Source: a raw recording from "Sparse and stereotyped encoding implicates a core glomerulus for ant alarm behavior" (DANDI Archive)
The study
The authors image odour-evoked calcium responses in the antennal lobe, the brain's first smell centre, of living clonal raider ants (Ooceraea biroi), to ask how alarm pheromones are represented across glomeruli and how alike this is between individuals. Ants received alarm pheromones, general odorants or paraffin oil (negative control).

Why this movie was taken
It is one of many recordings, from the unilateral alarm pheromone set; nobody chose it for what it shows. A worker aged 91-98 days expresses GCaMP6s in olfactory sensory neurons, whose axons end in the glomeruli; brighter means higher calcium. The alarm pheromone 4-methyl-3-hexanol (12%) is given from 2.3 to 7.3 s (archive: 5 s, triggered at 3 s). Right antennal lobe; up is lateral, right anterior, but the picture may be rotated or mirrored. Left: fluorescence, dim planes brightened. Right: largest dF/F among planes against the first two volumes, black (0% or less) to white (+372%); falls are not shown. Two-photon maximum projection of 8 of 33 planes, 15 µm apart, 35-140 µm deep, so depth is lost. 40 volumes, about 1.2 s apart, 0-47.18 s; 0.385 µm per pixel. Sideways shifts were corrected; tissue movement or depth drift can still leave speckle, patches or bright edges on the right.

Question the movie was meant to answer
Does fluorescence in the antennal lobe change around the odour period and, if so, where, when and for how long?

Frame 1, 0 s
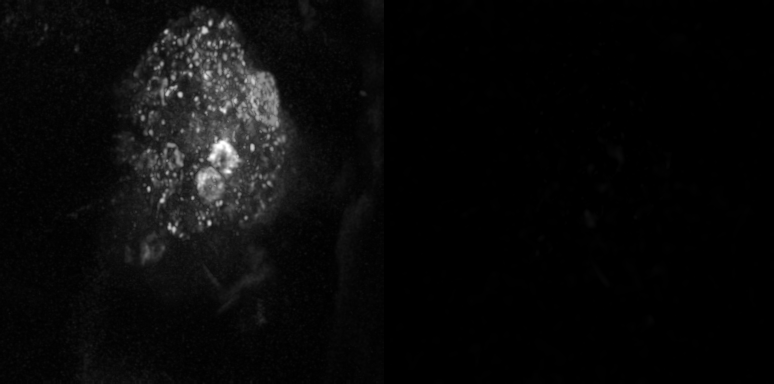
The antennal lobe is at rest, about two seconds before the odour arrives. Olfactory sensory neurons in the antenna send axons into this lobe. In insects generally, neurons carrying the same odorant receptor converge on the same glomerulus, where they synapse onto projection neurons and local interneurons. Clonal raider ants have about 500 glomeruli, so an odour's identity could be carried by which ones become active. Odorant binding depolarises the sensory neurons, spikes reach their terminals, and calcium enters to trigger transmitter release. GCaMP6s reports that calcium, so this movie shows the input to the lobe rather than its output. The experiment asks whether 4-methyl-3-hexanol excites many glomeruli or a select few, and for how long.

The resting lobe already glows: a few compact, rounded glomeruli stand out, two of them adjacent and one larger at the lobe's margin, amid many bright puncta. Their brightness probably combines indicator level, axon density and resting calcium, so it does not mark them as odour-responsive. The puncta may be axonal swellings or indicator aggregates. The dF/F map is almost black, with only faint smudges, as expected because this volume helps define the baseline; the smudges are probably noise or slight movement.

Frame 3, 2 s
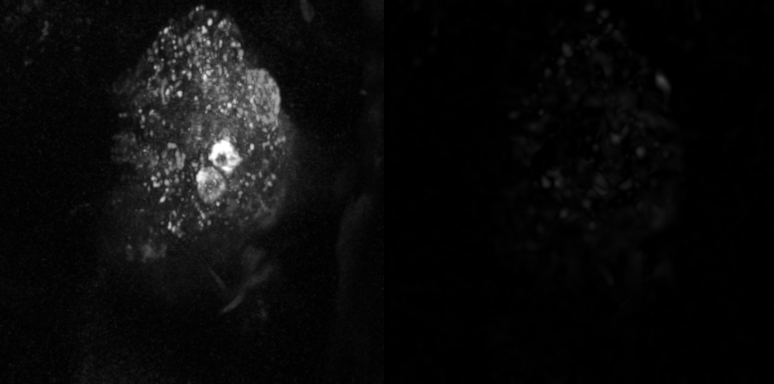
The sensory terminals show no clear glomerular response yet, although this volume falls at about odour onset. Vapour must still reach the antenna, enter the cuticular pores and trigger spikes that travel to the lobe, and GCaMP6s takes additional tenths of a second to brighten, so a weak or absent signal here is unsurprising.

What changed is mostly the tissue itself. Many puncta are displaced or replaced by others, most obviously on the side of the lobe away from the large marginal glomerulus, and the dF/F map shows scattered specks and a thin bright rim along that glomerulus instead of filled, rounded glomeruli. That pattern fits the brain shifting or deforming, probably from muscle contraction or haemolymph pumping; one volume cannot say whether the odour's arrival provoked it. The brightest of the two adjacent glomeruli looks slightly brighter, but it began brightening before the odour and barely registers in dF/F, so spontaneous activity or a small depth shift could explain it.

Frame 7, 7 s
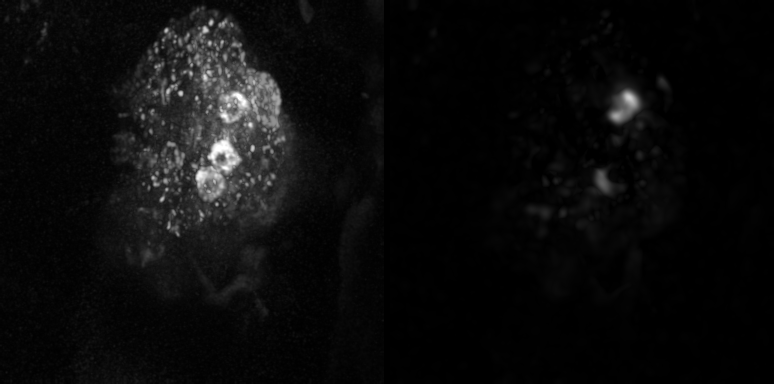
Olfactory sensory axons now load calcium in a select part of the lobe. One glomerulus just inside the large marginal one, inconspicuous before, has become a bright ring with a strong, filled dF/F patch. A faint rise there one volume earlier makes this a fast build-up rather than a jump in position. A weaker crescent lies over the dimmer of the two adjacent glomeruli. The brighter neighbour barely registers, so its earlier brightening was probably unrelated to the odour.

The ring probably reflects sensory terminals packed around the glomerulus's rim, as in honeybees. Most of the lobe stays dark in dF/F, pointing to few responding receptor types, at least in these planes.

The response emerges about four seconds after nominal onset, too late for transduction and indicator kinetics alone; slow vapour delivery is a likely cause. The scattered specks from tissue shift have weakened just as the glomeruli brightened, so motion is an unlikely cause of the strong patch, though it could shape the crescent.

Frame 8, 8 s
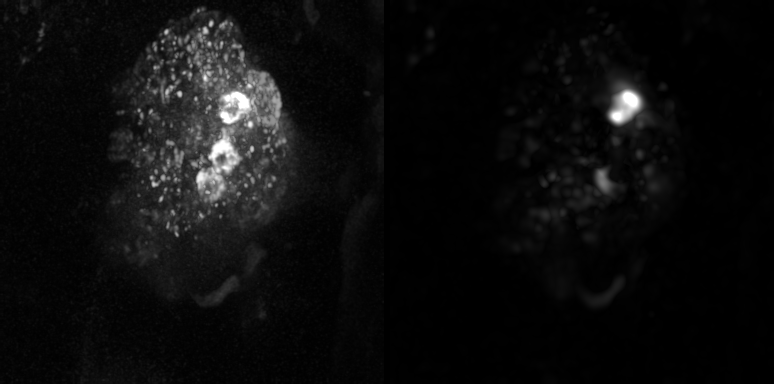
Calcium in the responding glomerulus is still climbing, although the odour pulse nominally ended about a second ago. Its ring of presumed sensory terminals is brighter and stays in place, while its dF/F patch nearly doubles and its brightest parts now clip at the top of the scale. Continued input fits the late start: lingering vapour probably keeps the receptors occupied, and GCaMP6s sums spikes faster than its signal decays. The two strongest spots within the patch may reflect uneven terminal density or a dimmer local baseline, rather than two glomeruli.

The crescent over the dimmer adjacent glomerulus rises too, by about a third, so it grows with the strong response but less steeply. It may be a weaker input to part of that glomerulus, or an edge left by displacement. A second trial of this odour in the same ant gives a crescent in the same place as its main glomerulus responds, which favours weak input.

The tissue has shifted again: puncta have rearranged, diffuse specks have returned, and a band-like structure outside the lobe has moved, leaving its own dF/F arc. These faint signals do not by themselves show broader recruitment; the strong response is still in one glomerulus.

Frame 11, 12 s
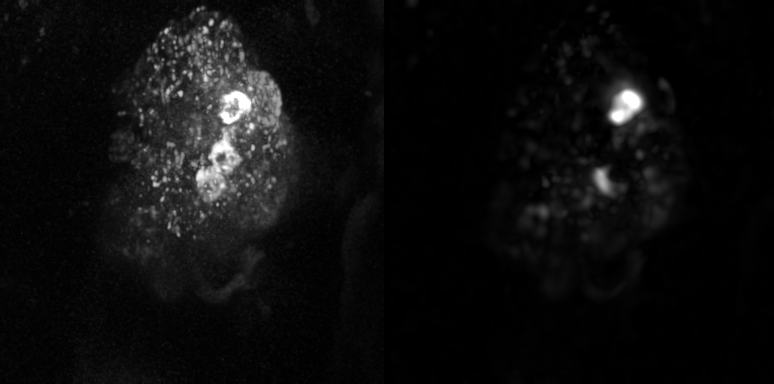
The strongly responding glomerulus holds its high calcium nearly five seconds after the nominal end of the pulse. Its terminals stay bright in a fixed ring, and its dF/F patch settles near the top of the scale, where clipping could hide a further rise. GCaMP6s decays slowly, but an indicator merely relaxing would probably have dimmed by now, so the sensory axons are probably still firing, driven by lingering vapour or by slow receptor deactivation. In moths, odour held on delivery tubing was found to account for much of such sustained firing (PMC11449909).

The crescent on the dimmer adjacent glomerulus is roughly level to 11 s, then steps up at 12 s. It keeps its place while the band outside the lobe shifts back and forth, and that glomerulus as a whole is brighter than before the odour. This favours a weak response over motion alone, although a depth shift could exaggerate the step.

Broad, faint patches also grow toward the lobe's edges. They are irregular and accompany tissue shift, but several lie where this odour also raised the signal in a second trial of this ant, and where 3% 4-methyl-3-heptanol did not. Some are therefore probably weak inputs too.

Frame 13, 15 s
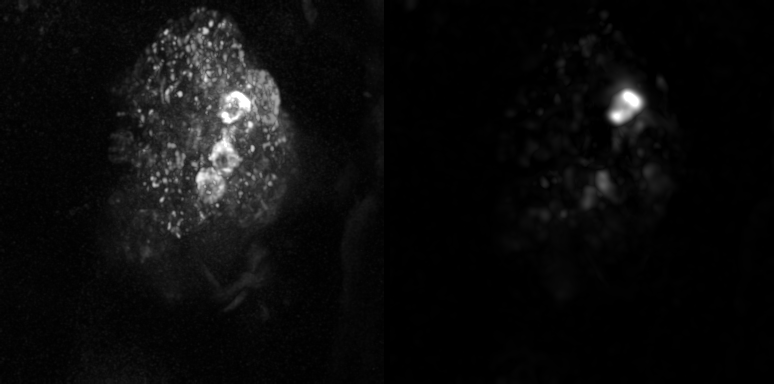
The main responding glomerulus still holds most of its calcium almost eight seconds after the nominal end of the pulse, but its sensory terminals may be starting to recover. Its ring stays bright and in place, while its dF/F patch loses about 15% since 12 s, most visibly between the two strongest spots. So small a drop, over so few volumes, suggests that receptor drive is waning slowly, probably with residual vapour or slow receptor deactivation, rather than stopping abruptly. Clipping could hide a larger fall in the brightest parts.

The crescent on the dimmer adjacent glomerulus falls by half, to slightly below its level at 8-11 s, so its step at 12 s was probably mostly displacement. The band outside the lobe changes shape as its dF/F arc disappears, and the broad patches near the lobe's edges also dim. What remains of the crescent, and a second small patch at the opposite edge of that glomerulus that holds its level, lie where a second trial of this odour in the same ant also raised the signal. A weak input there, distorted by movement, fits better than movement alone.

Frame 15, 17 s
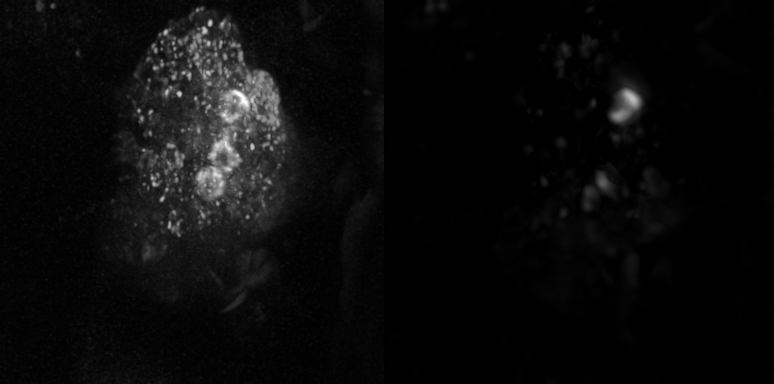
The responding glomerulus now shows a large drop in signal, about ten seconds after the nominal end of the pulse, but falling calcium may not explain all of it. Its dF/F patch barely changes until 16 s, then drops by more than 40% in a single volume. Sensory axons that stop firing could produce such a fall as their terminals clear calcium and GCaMP6s releases it.

The tissue also shifts in that same volume: puncta disappear along the lobe margin opposite the large marginal glomerulus, and the responding glomerulus's ring becomes a partial arc, as if a different level of it were being sampled. Displacement therefore probably contributes. A sustained decline would favour recovery, a rebound motion.

The crescent on the dimmer adjacent glomerulus dims in the same volume, by about a quarter, and the brighter neighbour dims with it, as a change in the sampled level would cause. The second patch at the opposite edge changes little.

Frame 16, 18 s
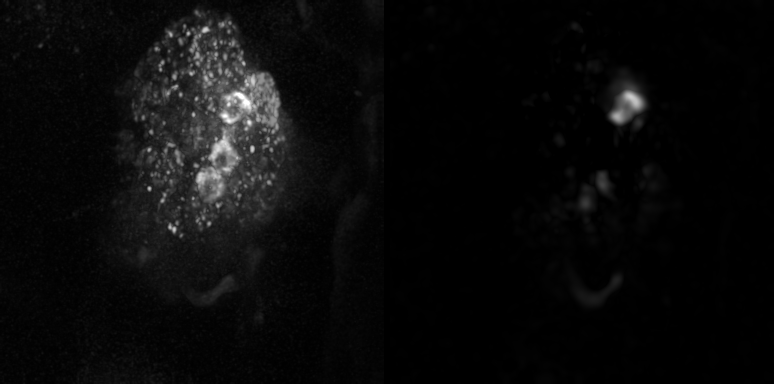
The responding glomerulus regains a little signal about eleven seconds after the nominal end of the pulse, roughly a fifth of what it lost at 17 s. The partial arc becomes a nearly complete ring again, and its dF/F patch brightens, with its two strong spots on opposite sides of the rim. In the same volume the band outside the lobe and its dF/F arc reappear and puncta rearrange, so movement can account for part of both the loss and the regain. A fresh burst of firing could also raise calcium, but would not explain those other changes. The two neighbouring glomeruli stay dim and specks stay sparse, so the tissue has not simply returned to its level at 16 s.

The terminals still hold substantial calcium, probably from lingering vapour or slow receptor deactivation. Any underlying recovery is hard to separate from movement here.

The crescent at the edge of the dimmer adjacent glomerulus persists but does not rebound in this volume. No other glomerulus matches the main one, so the strong response remains in one.

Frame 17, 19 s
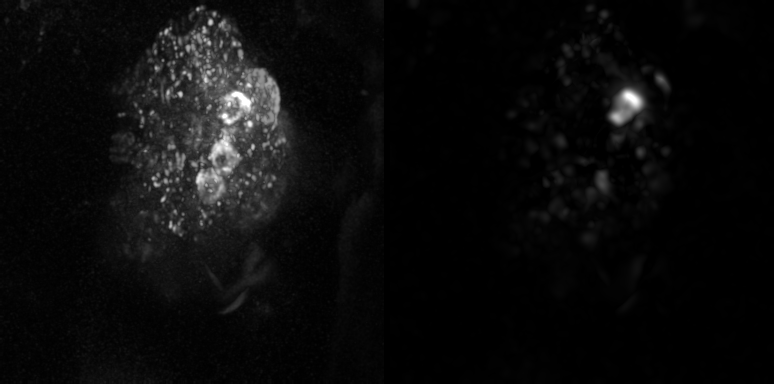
The responding glomerulus keeps its high calcium about twelve seconds after the nominal end of the pulse, and its signal rebounds further, now making up more than half of the loss at 17 s. Its ring stays in place, brightest on the side facing the large marginal glomerulus, and there its dF/F patch again reaches the top of the scale, while the opposite spot stays weaker. This supports displacement as a main cause of the dip, on top of a gradual decline, and suggests that its sensory axons are still being driven, probably by lingering vapour or slow receptor deactivation.

The brain has shifted again: puncta rearrange across the lobe, the band outside it gives way to thin crossing strands, and specks and a rim on the large marginal glomerulus return in dF/F. A similar pattern appeared at 2 s without the strong patch, so this kind of movement alone does not readily create the main response.

The crescent on the dimmer adjacent glomerulus brightens by about a quarter along with the main response, while the patch at its opposite edge is lost among the specks.

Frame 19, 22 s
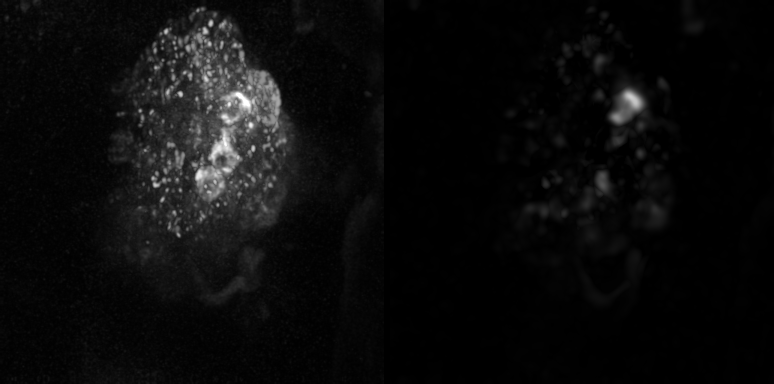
The responding glomerulus may be starting to clear calcium, about 15 seconds after the nominal end of the pulse. Its dF/F patch dims over two successive volumes, from near the top of the scale to a clearly lower level, yet keeps its outline and its two strong spots, while its ring thins without becoming the partial arc seen at 17 s. A stepwise fall across the whole patch fits sensory axons firing less as vapour clears or receptors deactivate, with GCaMP6s lagging behind. The signal nevertheless remains well above baseline.

Movement could still contribute, especially at 22 s, when the band outside the lobe changes shape and broad, faint dF/F patches reappear near the lobe's edges. Those patches resemble the earlier movement-linked ones and do not establish late recruitment. Only a continued decline would confirm recovery.

The edge patch on the dimmer adjacent glomerulus stays nearly constant as the main response falls, so it still follows a different course, compatible with a lasting depth offset or a weak, sustained input.

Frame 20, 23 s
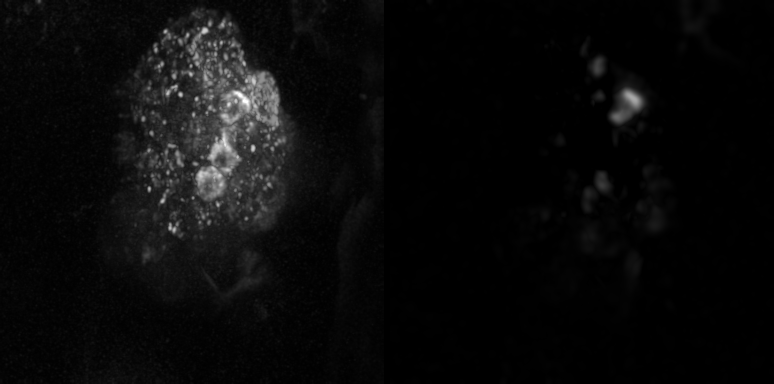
The responding glomerulus loses signal for a third successive volume, about sixteen seconds after the nominal end of the pulse, as expected if its sensory axons are recovering. Its dF/F patch dims by nearly a quarter across both strong spots but keeps its outline, while its ring stays in place. Most of the scattered specks vanish in the same volume, suggesting that the tissue has moved back closer to its baseline position, and the brighter of the two adjacent glomeruli dims too. A similar clearing of specks came with the dip at 17 s, so part of this step may be displacement rather than terminals clearing calcium. The signal remains far from baseline.

With the specks gone, two small patches stand out on the side of the responding glomerulus away from the large marginal one, the larger slightly brighter than before. They arise long after the pulse and are absent when the same odour is given again to this ant, so a local displacement is more likely than late input.

The two edge patches on the dimmer adjacent glomerulus both weaken by about a third, roughly in step with the main response.

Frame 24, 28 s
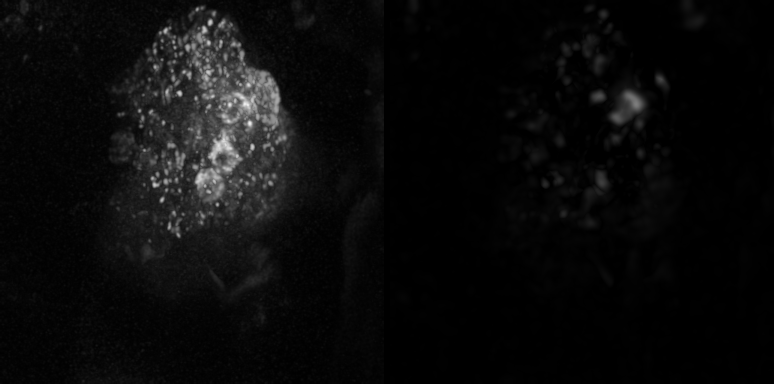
The responding glomerulus is still losing calcium about 21 seconds after the nominal end of the pulse, but slowly and unevenly. Its dF/F patch is nearly level from 23 to 27 s, then drops by about an eighth at 28 s, remaining well above baseline. This long tail suggests that a falling but persistent receptor drive still lets calcium into the sensory terminals; GCaMP6s decay alone would probably be faster.

The last drop is harder to credit to recovery. At 28 s the ring's bright arc fades as puncta stand out within it, and a dim rounded structure becomes clearer at the opposite lobe margin, so the sampled level has probably changed again. Specks also spread from 25 s.

Of the two small patches beside the responding glomerulus, the larger fades into those specks while the smaller brightens, where a single bright punctum has come into view. Such opposite changes during movement weaken the case for late odour input there. No new glomerulus shows a clear, filled response.

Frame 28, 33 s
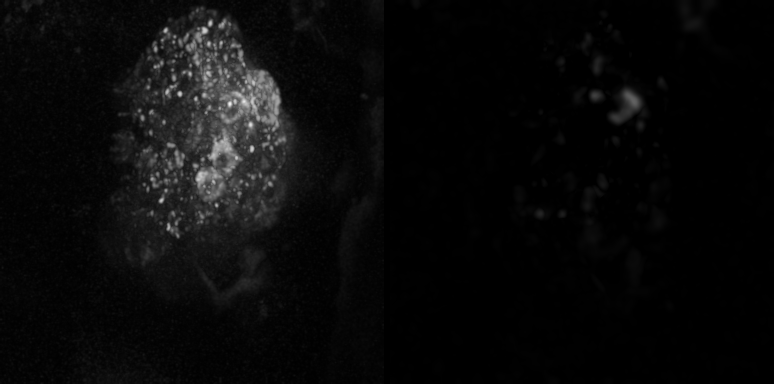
The responding glomerulus keeps losing calcium about 25 seconds after the nominal end of the pulse, in the same slow, uneven way. Its dF/F patch brightens slightly from 28 to 29-30 s, then falls by nearly a quarter at 31 s and again at 33 s, when the part facing away from the large marginal glomerulus fades and leaves a crescent. The glomerulus's ring is still visible in place.

Most specks and the rim on the large marginal glomerulus also fade at 33 s, so the tissue has probably moved again, perhaps nearer its baseline position, which could account for the crescent. At 23 s the specks were similarly sparse, yet the patch was almost twice as bright and fuller; that comparison makes a real decline more convincing than the last step alone. Residual receptor drive probably sustains the remaining calcium.

The smaller patch beside this glomerulus outlasts the specks and dims more slowly than the main response, as a lasting local displacement would. The edge patch on the dimmer adjacent glomerulus fades to a trace as the main response wanes.

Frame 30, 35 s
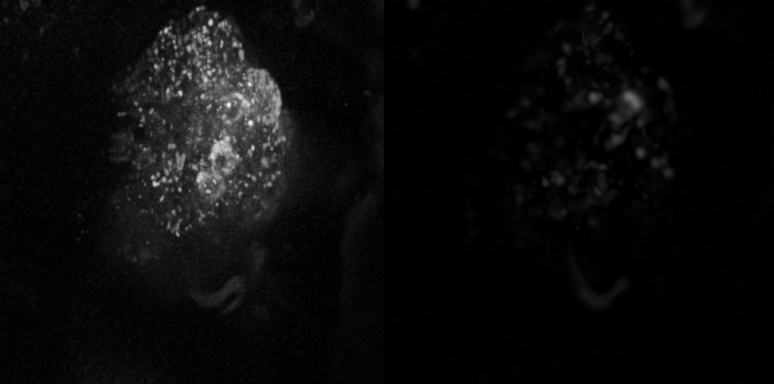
The responding glomerulus still holds some calcium nearly 28 seconds after the nominal end of the pulse, with no net loss over this interval. Its dF/F patch is marginally brighter at 34 and 35 s than at 33 s, a change small enough to come from movement. The sensory terminals are therefore probably in the slow tail of the response, with weak receptor drive offsetting calcium clearance.

At 35 s the hollow of the crescent partly fills with faint signal as the tissue shifts: specks spread across the lobe, and the band outside it curves into a new shape with its own dF/F arc. The crescent at 33 s was thus probably shaped partly by the sampled level, rather than by one side of the glomerulus recovering first.

The rim on the large marginal glomerulus returns at 34 s, again without a filled response. The smaller patch beside the responding glomerulus persists almost unchanged, which fits a lasting displacement better than odour input.

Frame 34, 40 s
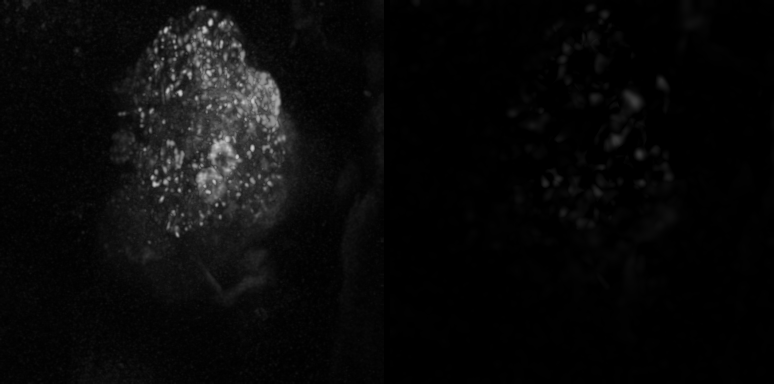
The responding glomerulus is still in its slow tail about 33 seconds after the nominal end of the pulse, its sensory terminals probably clearing calcium only a little faster than residual receptor drive replaces it. Its dF/F patch is nearly level from 35 to 36 s, slightly dimmer at 38 and 39 s, then clearly dimmer and smaller at 40 s. Through 39 s the band outside the lobe switches back and forth between two shapes, yet the patch does not alternate with it, so the movement producing that switch has little effect on this glomerulus.

The step at 40 s is different. The glomerulus's ring can barely be made out, its two bright neighbours blur, and many specks dim with the patch, so a changed sampling level probably exaggerates the loss of calcium. The smaller patch beside it fades in the same volume, which favours displacement there over weak odour input. No new glomerulus fills in.

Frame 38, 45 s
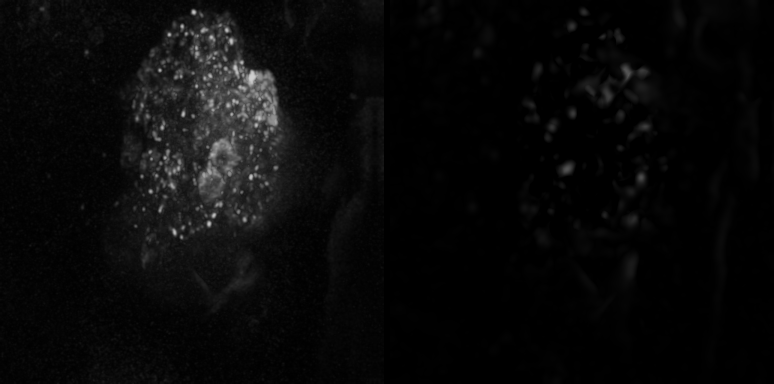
The responding glomerulus still holds a little calcium at 44 s, nearly 37 seconds after the nominal end of the pulse, so its sensory terminals have not fully recovered. At 41 s most specks vanish from the lobe, yet a compact dF/F patch remains, as bright as at 40 s; it then rises very slightly through 44 s. This residue is therefore hard to blame on displacement, whereas part of the loss at 40 s may have been. Weak receptor drive from lingering vapour or slow deactivation could sustain it. A second trial of this odour in the same ant leaves a residue of similar size at this time.

The smaller patch beside it also stands out at 41 s and persists, but it began long after the odour and has no counterpart in that second trial, so displacement remains the likelier cause.

At 45 s the whole lobe shifts: the marginal glomerulus changes outline, the two adjacent glomeruli dim, and puncta rearrange. Irregular fragments replace the patch and new spots appear elsewhere, so this volume shows neither recovery nor recruitment.

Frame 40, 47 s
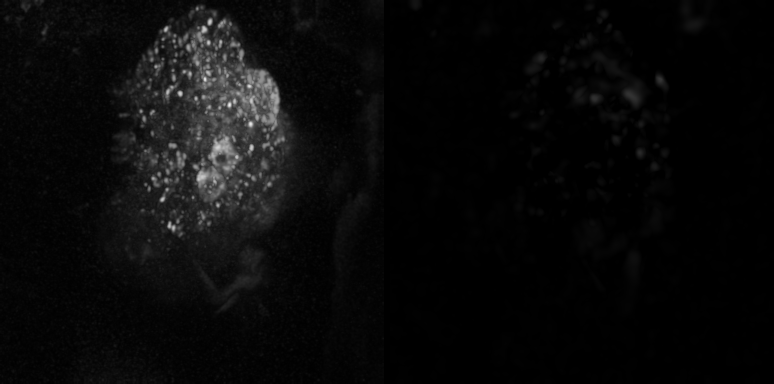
The responding glomerulus may still hold a trace of calcium as the movie ends, about 40 seconds after the nominal end of the pulse. The tissue stays displaced at 46 s, with fragments much as before, then moves back at 47 s: the large marginal glomerulus regains its rounded outline, the two adjacent glomeruli brighten, and most specks dim. A faint, compact dF/F patch then reappears just inside the marginal glomerulus, where the response was, supporting the view that the loss at 45 s was displacement. It is no stronger than the movement-related signal there before the response, so it is weak evidence on its own. The adjacent glomeruli gain no filled dF/F signal, so their brightening is a return to position rather than firing.

The smaller patch nearby also remains, and is still better explained by a lasting offset. Overall, this recording shows one strong response: late onset, a plateau outlasting the pulse, then slow, incomplete recovery. Weaker signals, chiefly the crescent on the dimmer adjacent glomerulus, rose and fell with it and are probably weak inputs distorted by movement. That fits sparse receptor recruitment with lingering vapour or slow deactivation, though unseen planes could hide other responders.

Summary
In the ant's antennal lobe, sensory axons deliver odour input to glomeruli. In insects generally, each glomerulus collects axons carrying the same receptor, so which glomeruli are active can signal odour identity. GCaMP6s reports calcium in these sensory axons, not the lobe's output.

At 0-2 s the lobe showed resting fluorescence and movement, but no clear response. One glomerulus just inside the large marginal one began to brighten at about 6 s, was strong by 7-8 s, and stayed near the top of the dF/F scale to 12 s, well after the pulse's nominal end at 7.3 s. Averaged over its patch the rise was at least 260%, with the brightest parts clipped. Its signal dipped at 17 s, partly through displacement, and rebounded by 19 s. It had halved by about 22 s, was near 55% above baseline at 33 s, and left a faint trace at 47 s. A weaker crescent on the dimmer adjacent glomerulus and faint patches nearby rose and fell with it. Slow vapour delivery could explain the late start; lingering vapour or persistent receptor activity could explain the long tail. Tissue movement distorted individual steps throughout.

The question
Largely answered. Fluorescence clearly rises in one glomerulus from about 6 s, peaks at 8-12 s, halves by about 22 s and is almost gone at 47 s. Its fixed position, filled dF/F patch and persistence through repeated shifts make movement alone an unlikely cause. A second trial of this odour in the same ant repeats the place, onset and slow decline, while 3% 4-methyl-3-heptanol, with similar movement, gives no strong patch there. The crescent, a patch beside it and a diffuse patch nearer the lobe's edge also recur in that second trial, so they are probably weaker responses. The small late patch beside the main glomerulus does not recur and is probably displacement. A sparse response fits earlier work, in which few of about 500 glomeruli respond to this ant's alarm pheromones (PMC11265976). Without a paraffin oil comparison the cause is not proven, the exact recovery time is blurred by movement, and only 8 of 33 planes are shown.

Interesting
1. The response starts late and long outlasts the pulse. In a second trial of this ant and in two other ants given the same odour, it also began at 6-7 s and took until at least 16 s to halve, so this is no accident of one trial. In moths, odour sticking to delivery tubing caused much of the sustained receptor firing, though some was probably physiological (PMC11449909). The persistence is convincing; its cause is not. Measure vapour at the antenna with a photoionisation detector and vary pulse length while recording antennal spikes.

2. The responding glomerulus appears as a ring with two strong dF/F spots. In honeybees sensory axons end mainly in the outer regions of glomeruli (PMC4148592); here terminals may line the rim unevenly, or two units may overlap in projection. I am fairly sure of the ring, unsure of the spots. Examine all planes separately, then stain axons and glomerular boundaries in the same brain.

3. The brightest of the two adjacent glomeruli brightens over the first seconds, then dims from about 7 s to well below its start. It also dims in the second trial and, less, with 3% 4-methyl-3-heptanol, yet is bright again at the start of each recording, while the marginal glomerulus falls by only about a tenth. Permanent bleaching is therefore unlikely. Spontaneous activity settling, presynaptic inhibition or a reversible depth shift could do this, so confidence in any one is low. Compare signed dF/F in motion-corrected volumes with paraffin oil trials, then block GABA receptors if the fall is odour-specific.

